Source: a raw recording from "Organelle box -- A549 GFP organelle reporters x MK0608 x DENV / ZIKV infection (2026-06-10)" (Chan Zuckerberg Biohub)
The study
Live human A549 lung adenocarcinoma cells carrying one GFP organelle marker and one mCherry virus reporter are imaged uninfected or infected, with MK-0608 (a chemical inhibitor of viral genome replication) or its solvent DMSO.

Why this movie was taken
It is one of 15 fields from the dengue-infected well given 30 uM MK-0608; uninfected wells with either treatment and an infected DMSO well are the comparisons. Fields of a well may overlap and are not replicates. Top left: GFP-G3BP1, a stress-granule marker (maximum projection, perhaps not the full cell depth). Top right: label-free phase, one plane. Bottom left: mCherry pAL40, a dengue infection sensor; from general knowledge, not the record, such sensors are anchored in the endoplasmic reticulum and enter the nucleus once cut by viral protease. Bottom right: merge, GFP green, mCherry magenta. Spinning-disk confocal, 0.352 µm per pixel, four frames at 0, 6, 12 and 18 h after the first; filming began a few hours after virus was added, dose not given. Fixed contrast, gamma 0.7, bright parts may saturate; no bleaching, drift or focus correction. Cells can move, divide or detach unseen between frames.

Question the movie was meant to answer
In dengue-infected cells given MK-0608, do the distributions of G3BP1 and the sensor, and the cells themselves, change over 18 h, and if so in which cells and when?

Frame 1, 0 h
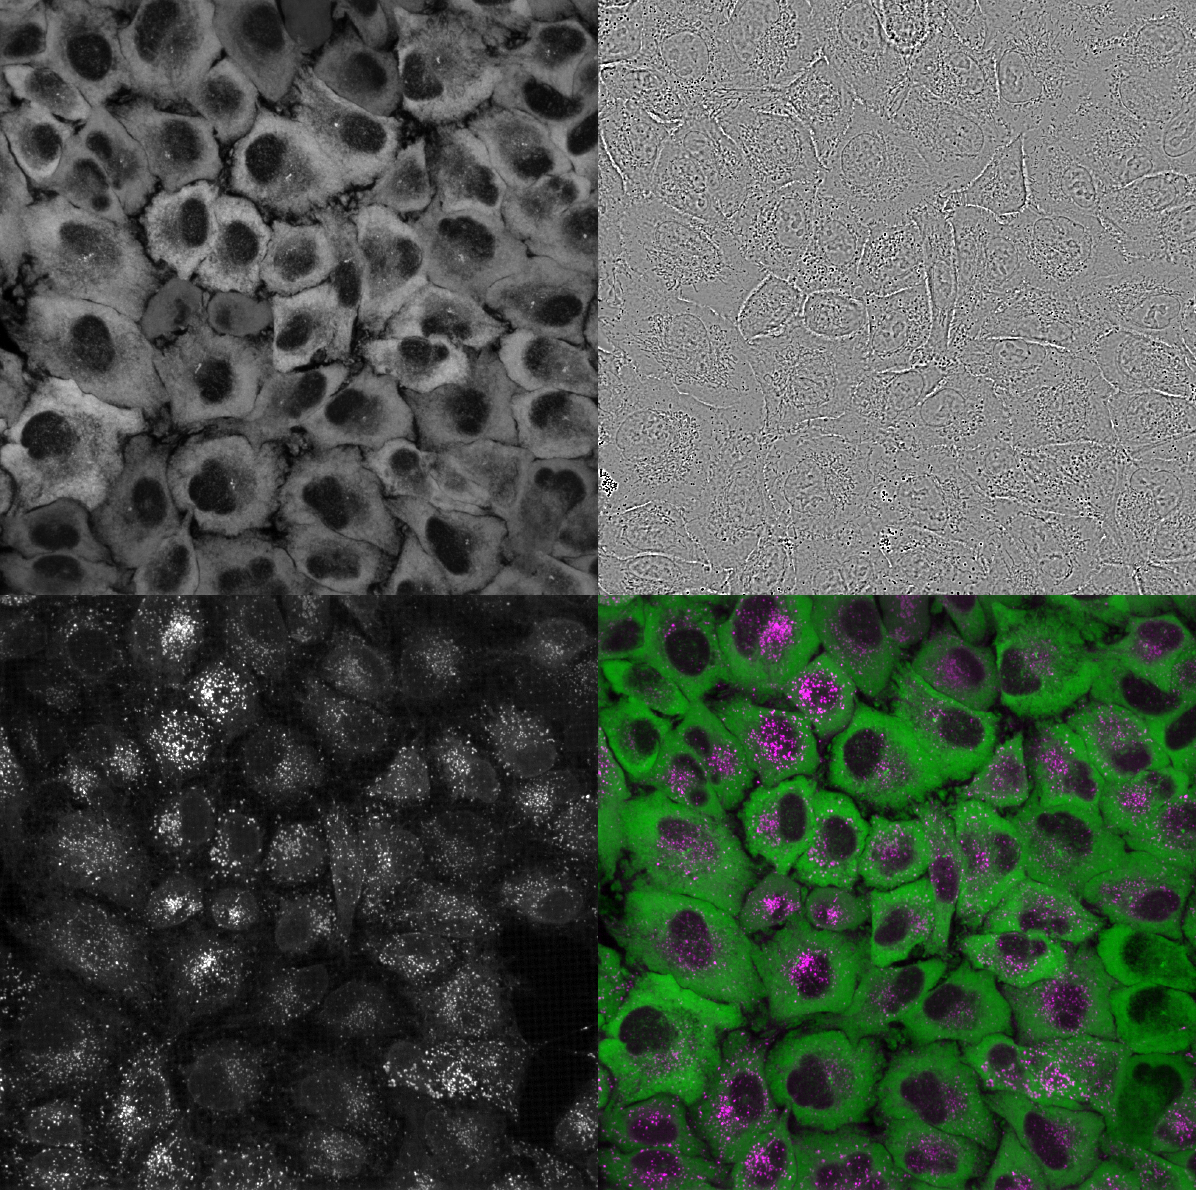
These A549 cells form a nearly confluent epithelial sheet in which dengue can be followed from two sides. Dengue's RNA genome is translated at the ER into a polyprotein that includes the NS2B-NS3 protease, and the viral polymerase then copies the genome, so protease builds up. MK-0608, a nucleoside analogue, should block that copying, leaving only protease made from incoming genomes, probably too little to send much cut sensor into nuclei. G3BP1 is an RNA-binding protein that normally stays dispersed in the cytoplasm and condenses with stalled mRNAs into stress granules when translation initiation fails.

At this first time point the cells look largely unstressed: G3BP1 fills the cytoplasm and is mostly excluded from nuclei, with only a few tiny specks or short rods beside some nuclei, unlike a field of stress granules; uninfected fields have the same specks. The sheet is dividing. Two small, smooth-edged neighbours with little G3BP1 and compact, crescent- or block-shaped nuclear shadows are probably sister cells that have just separated, and a rounded cell at the top border shows no G3BP1-free nucleus, so its envelope has probably broken down for mitosis.

Most sensor sits in cytoplasmic puncta, often clustered beside the nucleus; these may be lysosomes holding acid-resistant mCherry. A fainter cytoplasmic haze with thin rims around some nuclei fits uncut sensor in the ER and nuclear envelope. Several nuclei have a faint haze, but none clearly outshines its cytoplasm, as in uninfected cells, and a few cells at one edge have almost no sensor, so they cannot report infection. Which cells took up virus is not yet visible.

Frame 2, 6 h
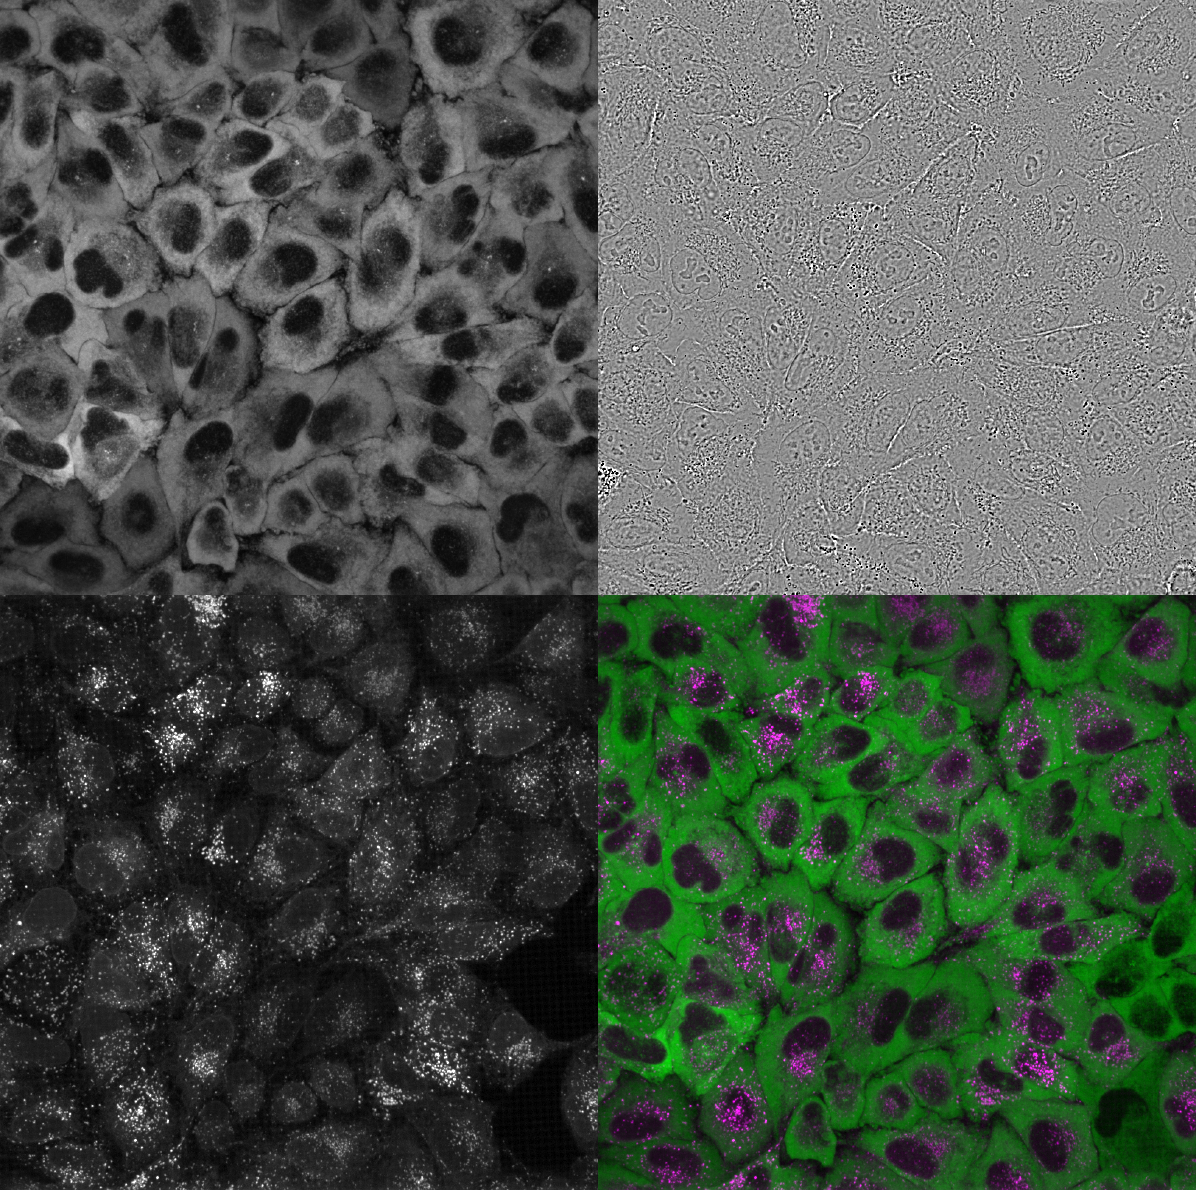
The epithelium has kept growing and rearranging without a visible stress response. More nuclei are packed into the field, roughly a fifth more by eye, many in small adjacent pairs, and most of the gaps between cells have closed. Division followed by spreading probably explains this, although no cell is clearly caught in mitosis in this frame and migration could contribute. The two small, low-G3BP1 cells may have flattened into the dim cluster now near their old position, as newly separated sisters would, but six hours is too long to follow them confidently.

G3BP1 stays dispersed through the cytoplasm, with only sparse specks beside nuclei, so there is no sign of the widespread condensation expected when translation initiation fails. The sensor also remains mostly in cytoplasmic puncta, with thin rims at nuclear envelopes where uncut, membrane-anchored sensor would sit. A few nuclei, including one smooth nucleus at the left border, are slightly hazier than their cytoplasm, but uninfected fields at this time contain similar nuclei, so the haze is too weak to call infection.

The infected DMSO fields differ sharply: more than half of their sensor-expressing nuclei are already filled, against almost none here. The virus has therefore had time to make enough protease without drug, and the delay here is what slowed genome replication would produce. The comparison is of single wells, with sparser cells in DMSO. In another dengue line with an ER-anchored sensor, nuclear entry began about 8 h after infection and mock cells showed none [PMC9640912]. The sensor-poor patch persists and remains uninformative.

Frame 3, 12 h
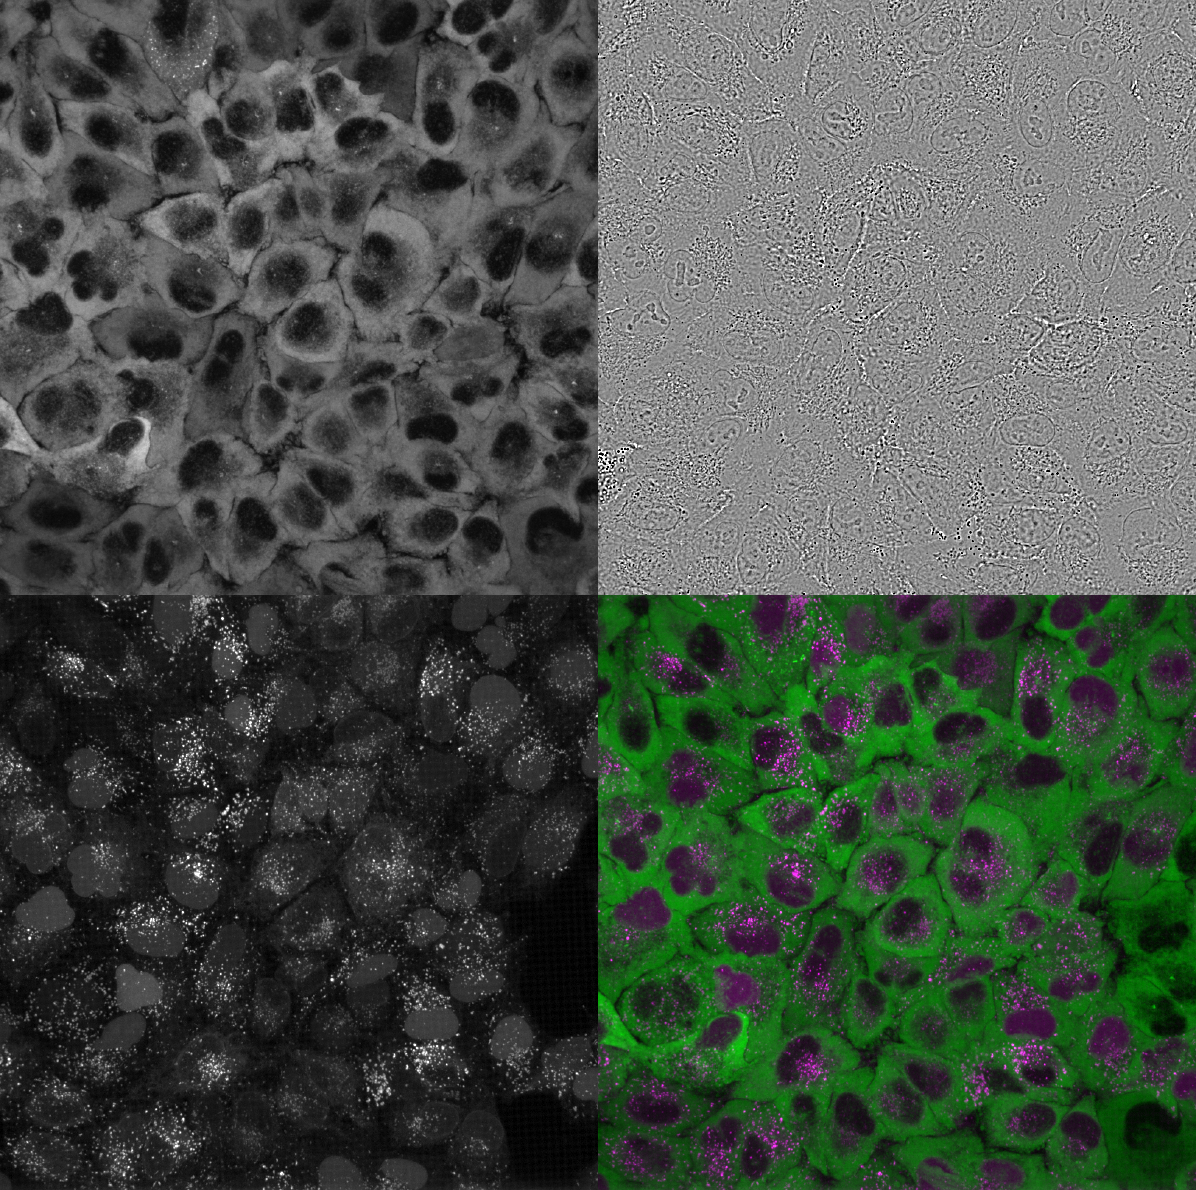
The sensor has now moved into the nuclei of many cells, the first clear sign of infection-like protease activity here. Roughly a third of sensor-expressing nuclei are evenly filled and outshine their cytoplasm, while neighbours stay unfilled. The nucleus at the left border, only slightly hazy at 6 h, appears to be among the filled ones and is about twice as bright. The filling fits viral protease freeing the sensor from the ER, with cells differing in when or whether they were infected. Uninfected fields, with or without MK-0608, show no comparable wave of filling at this time, so neither the drug nor culture time explains it.

My expectation that MK-0608 would leave too little protease is therefore too strong: replication may be incompletely blocked, or protease from incoming genomes may suffice as cut sensor accumulates. The drug well still lags, because more than nine in ten sensor-expressing nuclei are filled in the infected DMSO fields at this time.

Most filled cells keep G3BP1 dispersed and remain spread in the sheet, so sensor cutting precedes any general stress or death. One cell near the top has a filled nucleus and many new G3BP1 puncta, possibly stress granules; DMSO-infected fields have a few such cells now. A smooth, oval cell without a G3BP1-free nucleus, with sensor spread through it, is probably in mitosis. The sensor-poor patch remains uninformative.

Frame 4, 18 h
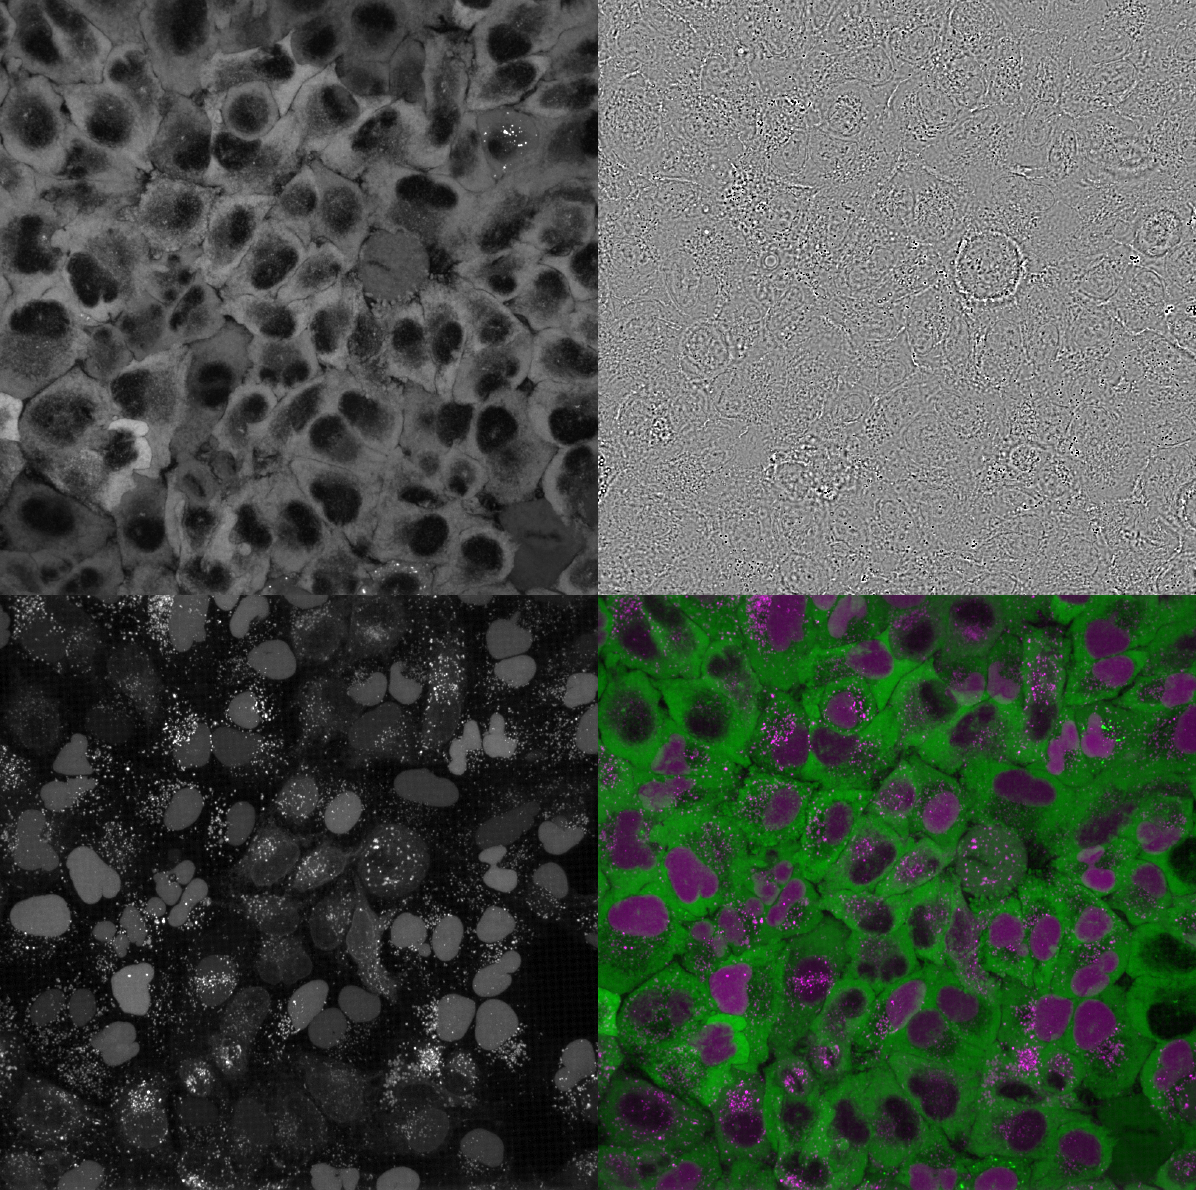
Sensor cleavage has spread and deepened. Roughly two thirds of the nuclei in sensor-expressing cells now look filled. Two that were already filled, at the left border and beside the cell with the most G3BP1, have brightened in place by about 1.5- to 1.7-fold. Around many filled nuclei little sensor remains except puncta, as expected if protease keeps releasing it. MK-0608 has therefore not prevented this signal, but the comparison fits a slower and weaker one: in DMSO-infected fields more than nine in ten sensor-expressing nuclei are filled and stand out more strongly from their cytoplasm, whereas uninfected nuclei remain at background. Some nuclei here stay dim, and the sensor-poor patch remains uninformative.

G3BP1 condensation is still rare. One cell near the upper right, with a filled nucleus, has bright puncta resembling stress granules and weak diffuse G3BP1, as if the dispersed pool had condensed, and another at the lower edge has smaller ones. DMSO-infected fields now hold about a dozen or more such cells each, so condensation appears to accompany more advanced infection. The puncta seen near the top at 12 h are gone from that place; they may have dissolved, or the cell moved.

Two cells with G3BP1-excluding bars resembling metaphase plates show that division continues. One lies in the sensor-poor patch; in the other, rounded cell, sensor is cell-wide, so nuclear entry cannot be scored. Two small neighbours with compact, bar-like nuclear shadows and unfilled nuclei are probably sisters just after division. No widespread death or detachment is visible.

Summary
Dengue's genome is translated at the ER into a polyprotein that includes its protease. When that protease cuts the sensor, mCherry can enter the nucleus, while GFP-G3BP1 reports stress granules. At 0 h, A549 cells formed a nearly confluent, dividing sheet with dispersed cytoplasmic G3BP1 and sensor mainly in cytoplasmic puncta. By 6 h the sheet was more crowded, probably through division, and the faint haze in a few nuclei was no more than uninfected cells show. By 12 h roughly a third of sensor-expressing nuclei had filled, and by 18 h roughly two thirds had; some early ones brightened further. This order fits protease accumulating at different rates in different cells. G3BP1 stayed dispersed in most of them: one cell had granule-like puncta at 12 h, and two did at 18 h. Cells resembling mitotic or just-divided ones at 0 and 18 h, and one mitosis-like cell at 12 h, show that division continued, and no widespread death or detachment was visible. Sensor cutting therefore came without general stress-granule formation.

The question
Largely answered for the sensor. Its distribution changes clearly: background at 0 and 6 h, nuclear filling in many cells at 12 h, and more, brighter nuclei at 18 h. Other cells stay unfilled, and the sensor-poor patch cannot be scored. G3BP1 changes only in rare cells with filled nuclei, at 12 and 18 h. The cells become more crowded and keep dividing without obvious widespread damage. Comparison fields give this meaning. One uninfected DMSO field and one uninfected MK-0608 field show no wave of nuclear filling, so the filling tracks infection. In two infected DMSO fields more than half of sensor-expressing nuclei are filled by 6 h and about nine in ten or more by 12 h, with many G3BP1-punctate cells by 18 h. The signal under MK-0608 is thus later, by roughly 6 h or more, and weaker, but not prevented. Single wells, fields that are not replicates, and sparser cells in the infected DMSO fields limit how firmly the drug can be named as the cause. Six-hour gaps leave exact onset and most cell identities unknown.

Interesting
First, nuclear filling is common but G3BP1 puncta are rare here, while the DMSO-infected fields go on to show many punctate cells. Granules may therefore need a later or heavier infection than MK-0608 has yet allowed, which fits their scarcity here better than simple suppression by dengue. In Huh7 cells dengue produced no detectable granules and weakened the arsenite response [PMC5225315], so cell type or the GFP-G3BP1 itself may matter; one uninfected cell also had bright specks. Brief granules could still be missed. Confidence in the mismatch is high, in its cause moderate. Filming every few minutes, staining for a second granule protein and viral RNA, and challenging cells with arsenite would separate these.

Second, filled nuclei often sit in similar adjacent pairs at 18 h. Daughters may inherit virus or cut sensor, or neighbours may be infected together. Confidence is low, because unfilled pairs also occur, including one that seems just divided. Lineage tracking, with viral RNA staining, would test this.

Third, several cells have lobed nuclei or clusters of small ones, and at 18 h some clusters are filled with sensor. The small bodies probably still import or retain protein. Lobing is already present early and is common in uninfected fields from 0 h, so A549 or line instability is much more likely than infection; confidence is fairly high. DNA and lamin staining, with counts across all four conditions, would tell.

